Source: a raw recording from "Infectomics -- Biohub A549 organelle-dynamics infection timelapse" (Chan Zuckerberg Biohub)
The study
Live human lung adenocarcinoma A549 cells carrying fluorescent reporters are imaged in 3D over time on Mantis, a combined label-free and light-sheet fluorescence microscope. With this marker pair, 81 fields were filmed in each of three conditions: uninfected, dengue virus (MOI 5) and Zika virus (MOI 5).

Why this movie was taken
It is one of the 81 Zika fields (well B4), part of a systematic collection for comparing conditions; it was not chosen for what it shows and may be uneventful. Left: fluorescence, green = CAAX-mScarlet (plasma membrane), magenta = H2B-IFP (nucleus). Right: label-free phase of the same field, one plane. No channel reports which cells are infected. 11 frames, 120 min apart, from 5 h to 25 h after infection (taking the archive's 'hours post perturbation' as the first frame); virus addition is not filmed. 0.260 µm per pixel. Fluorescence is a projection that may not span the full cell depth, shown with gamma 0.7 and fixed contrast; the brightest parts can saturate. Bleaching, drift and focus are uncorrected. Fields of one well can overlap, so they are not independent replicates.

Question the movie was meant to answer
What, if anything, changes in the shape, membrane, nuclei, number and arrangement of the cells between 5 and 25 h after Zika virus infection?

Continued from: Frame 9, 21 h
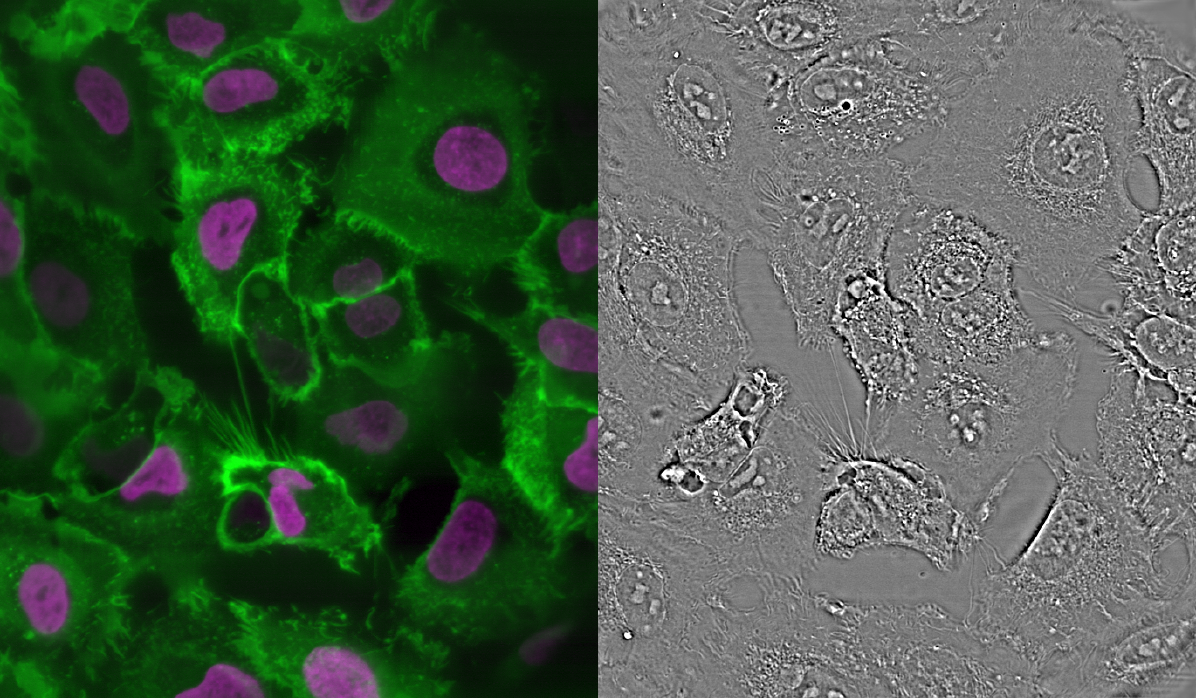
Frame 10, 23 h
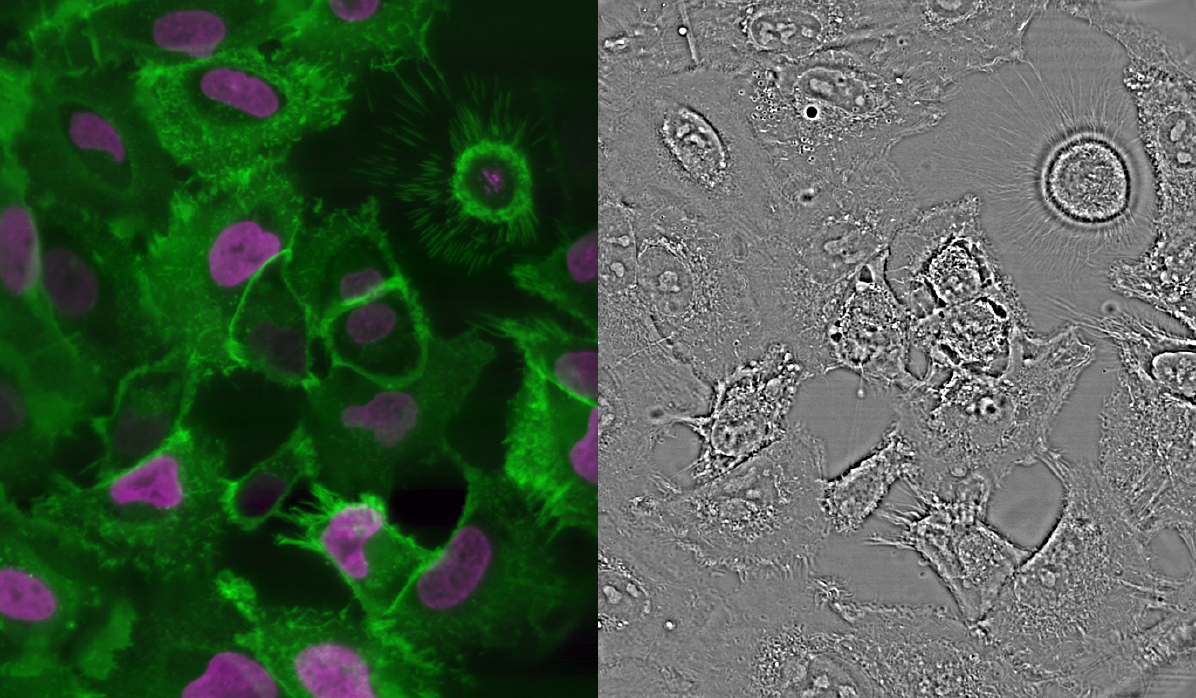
The large flat cell on the upper right has entered mitosis, so division is still beginning at 23 h after Zika exposure. It has dismantled its broad adhesions and rounded into a smooth, highly refractile ball, anchored to its old footprint by a halo of CAAX-lined retraction fibres. Its H2B has shrunk to a small, broken central patch, which fits condensed chromosomes. The stage is unclear, because a tall cell may exceed the projection depth. Its smooth contour and intact anchoring fibres argue against apoptotic rounding.

The small faint-H2B cell, previously ringed by membrane, now lies free and spread beside the bright-H2B cell. It was therefore tightly wrapped, or engulfed and released, but not destroyed. The bright-H2B cell has withdrawn, leaving fibres pointing toward it, and its nucleus is less deeply folded.

Stress-like texture is now spreading: the dim sisters, smooth until 19 h, and the faint-H2B cell beside them have become sharply granular and refractile, with dark clefts at their margins. Nuclei stay intact. Contraction after losing the neighbour's support or a late viral effect would both fit. The lower-left faint-H2B cell has lost its large vacuoles but stays granular, and the flattened upper cell's dark body has grown to nearly 3 µm.

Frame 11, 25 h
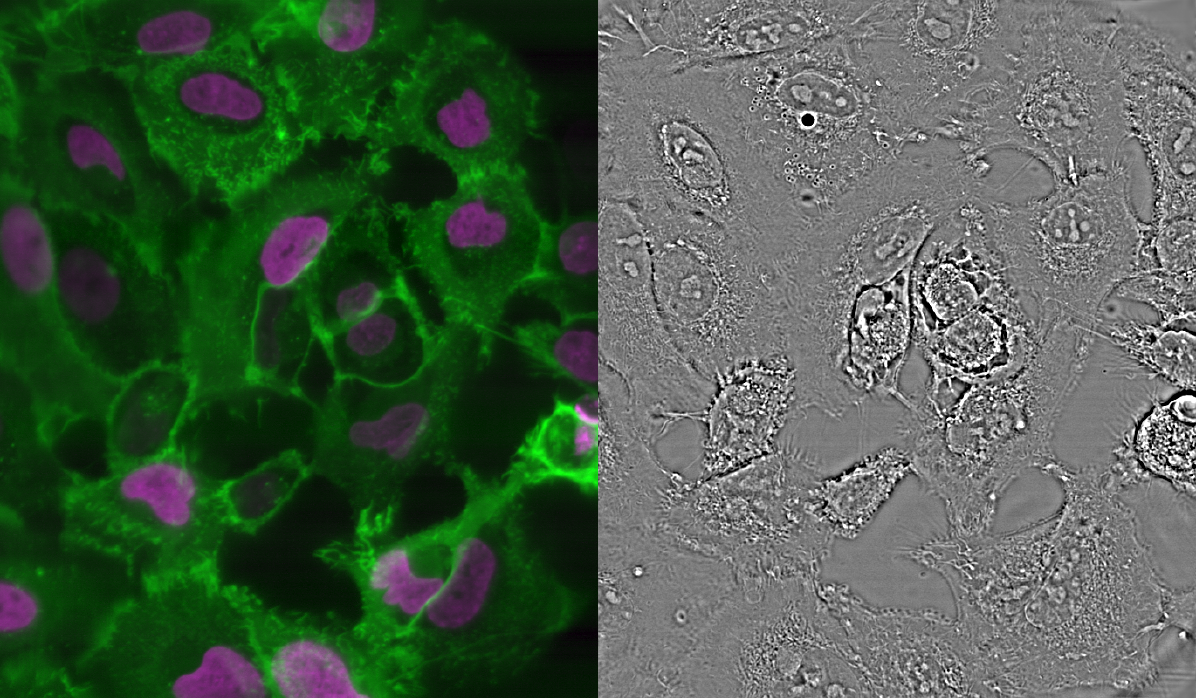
The large cell that rounded at 23 h has completed mitosis, so at least one cell could still divide between 23 and 25 h. Two daughters have respread over its old footprint and against their neighbours, each with one decondensed, slightly lobed nucleus and nucleoli back in phase. The sparse H2B at 23 h was therefore probably chromatin partly outside the projection, not chromatin loss.

At the right edge, a flat, membrane-rich cell has contracted into a refractile, coarsely granular, CAAX-bright body. Its H2B is split between an intense crescent capping a round inclusion and a separate compact patch. This favours death, or engulfed remains, over mitosis, though the edge hides part of it. A broad membrane process links it to the bright-H2B cell, whose nucleus has bent into a crescent.

The faint-H2B cell beside the dim sisters is squeezed thin along the upper central cell. It, the sisters and the other faint-H2B cells stay granular although their big neighbour has respread, which weakens its rounding as the cause; their nuclei are intact. The upper cell's dark body now exceeds 3 µm. Division and migration thus continue beside local, persistent stress. Three uninfected fields at this time lack such clusters of refractile cells, so a late Zika effect is plausible, but infection is unmarked and each condition here is one well.

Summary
A549 cells form a loose sheet in which adhesion, crawling and division compete, and those three processes drove most of the change here. Mitotic figures or rounding were caught at 7 h (late cytokinesis and a condensed star-shaped nucleus) and at 23 h; paired daughters followed by 9 and 25 h. Another division, around 11 h, is inferred from a new sister-like pair. A very dim-H2B cell with two nuclei at 9–13 h became two small cells by 17 h, through a missed mitosis or late separation. One sister pair kept its shared membrane from 9 to 25 h, whereas other presumed sisters separated by 13 h. Migrating cells repeatedly stretched contacts into strands, left retraction fibres and creased nuclei. Some stress-like states were transient: one cell bubbled from 11 to 19 h and flattened by 21 h, and a crescent-nucleus cell lost its hollow by 17 h. Late granularity was not: several faint-H2B cells and the dim sisters were rough and refractile at 23 and 25 h, with intact nuclei. One body at 9–13 h was probably a dead cell of unknown origin, and an edge cell was probably dying at 25 h.

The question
This movie answers what changes, and gives only a hint of whether Zika causes it. Visible nuclei rose from roughly 15 at 5 h to about 24 at 25 h, through division plus movement across the field edge, and the sheet filled some gaps. Cell shape and nuclear outline changed repeatedly, mostly with crowding or crawling and often reversibly. Membrane changes included ruffles, blebs, retraction fibres and CAAX puncta. No field-wide rounding or cell loss appears. However, the area of coarse, refractile phase texture rose from about 2% of this field at 5 h to 8% at 25 h. It also rose in two other fields of the same Zika well (about 2% to 5–6%), which by then held granular bodies with compact or fragmented H2B, while three uninfected fields fell to about 1% or less and stayed smooth, including one that began sparse. A late Zika effect is therefore plausible. It is not proven, because each condition here is one well, fields may overlap, and no label shows infection. The absence of widespread death is unsurprising: in other work wild-type A549 cells infected with Zika at low dose kept their confluency for six days, protected by RIG-I sensing (PMC7349056). Infection labels, replicate wells and later times are missing.

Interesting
First, several of the roughest cells late on were those with the faintest H2B. Infection might reduce reporter synthesis, or low expression might mark a lineage. The link is weak: the faintest cells were already faint at 9 h, the dim sisters' mother was already dim at 5 h, and other dim-H2B cells stayed flat and smooth to 25 h. Staining for Zika envelope protein or double-stranded RNA after tracking, compared with uninfected wells, would test it.

Second, one cell bubbled for about eight hours and recovered, then gained a round phase-dark body that grew from about 2 µm at 21 h to just over 3 µm at 25 h. I am fairly sure of the recovery and growth, less of the mechanism: blebbing or macropinocytosis for the bubbles, and an endocytic or ER-derived vacuole for the dark body. Zika can produce ER-derived vacuoles in other cells (PMC6971992), but similar-sized dark spots appear occasionally in uninfected fields. Dextran uptake and an ER marker would separate these.

Third, a small faint-H2B cell was ringed by membrane beside the bright-H2B cell at 21 h, then lay free at 23 h. This could be failed cell-in-cell invasion or simple wrapping; in other cells, entrapment reversible within hours and dependent on ROCK is known (PMC8885815). Faster imaging, full z-stacks and differently labelled mixed cells would show whether it was enclosed, and ROCK inhibition whether contractility drives it.

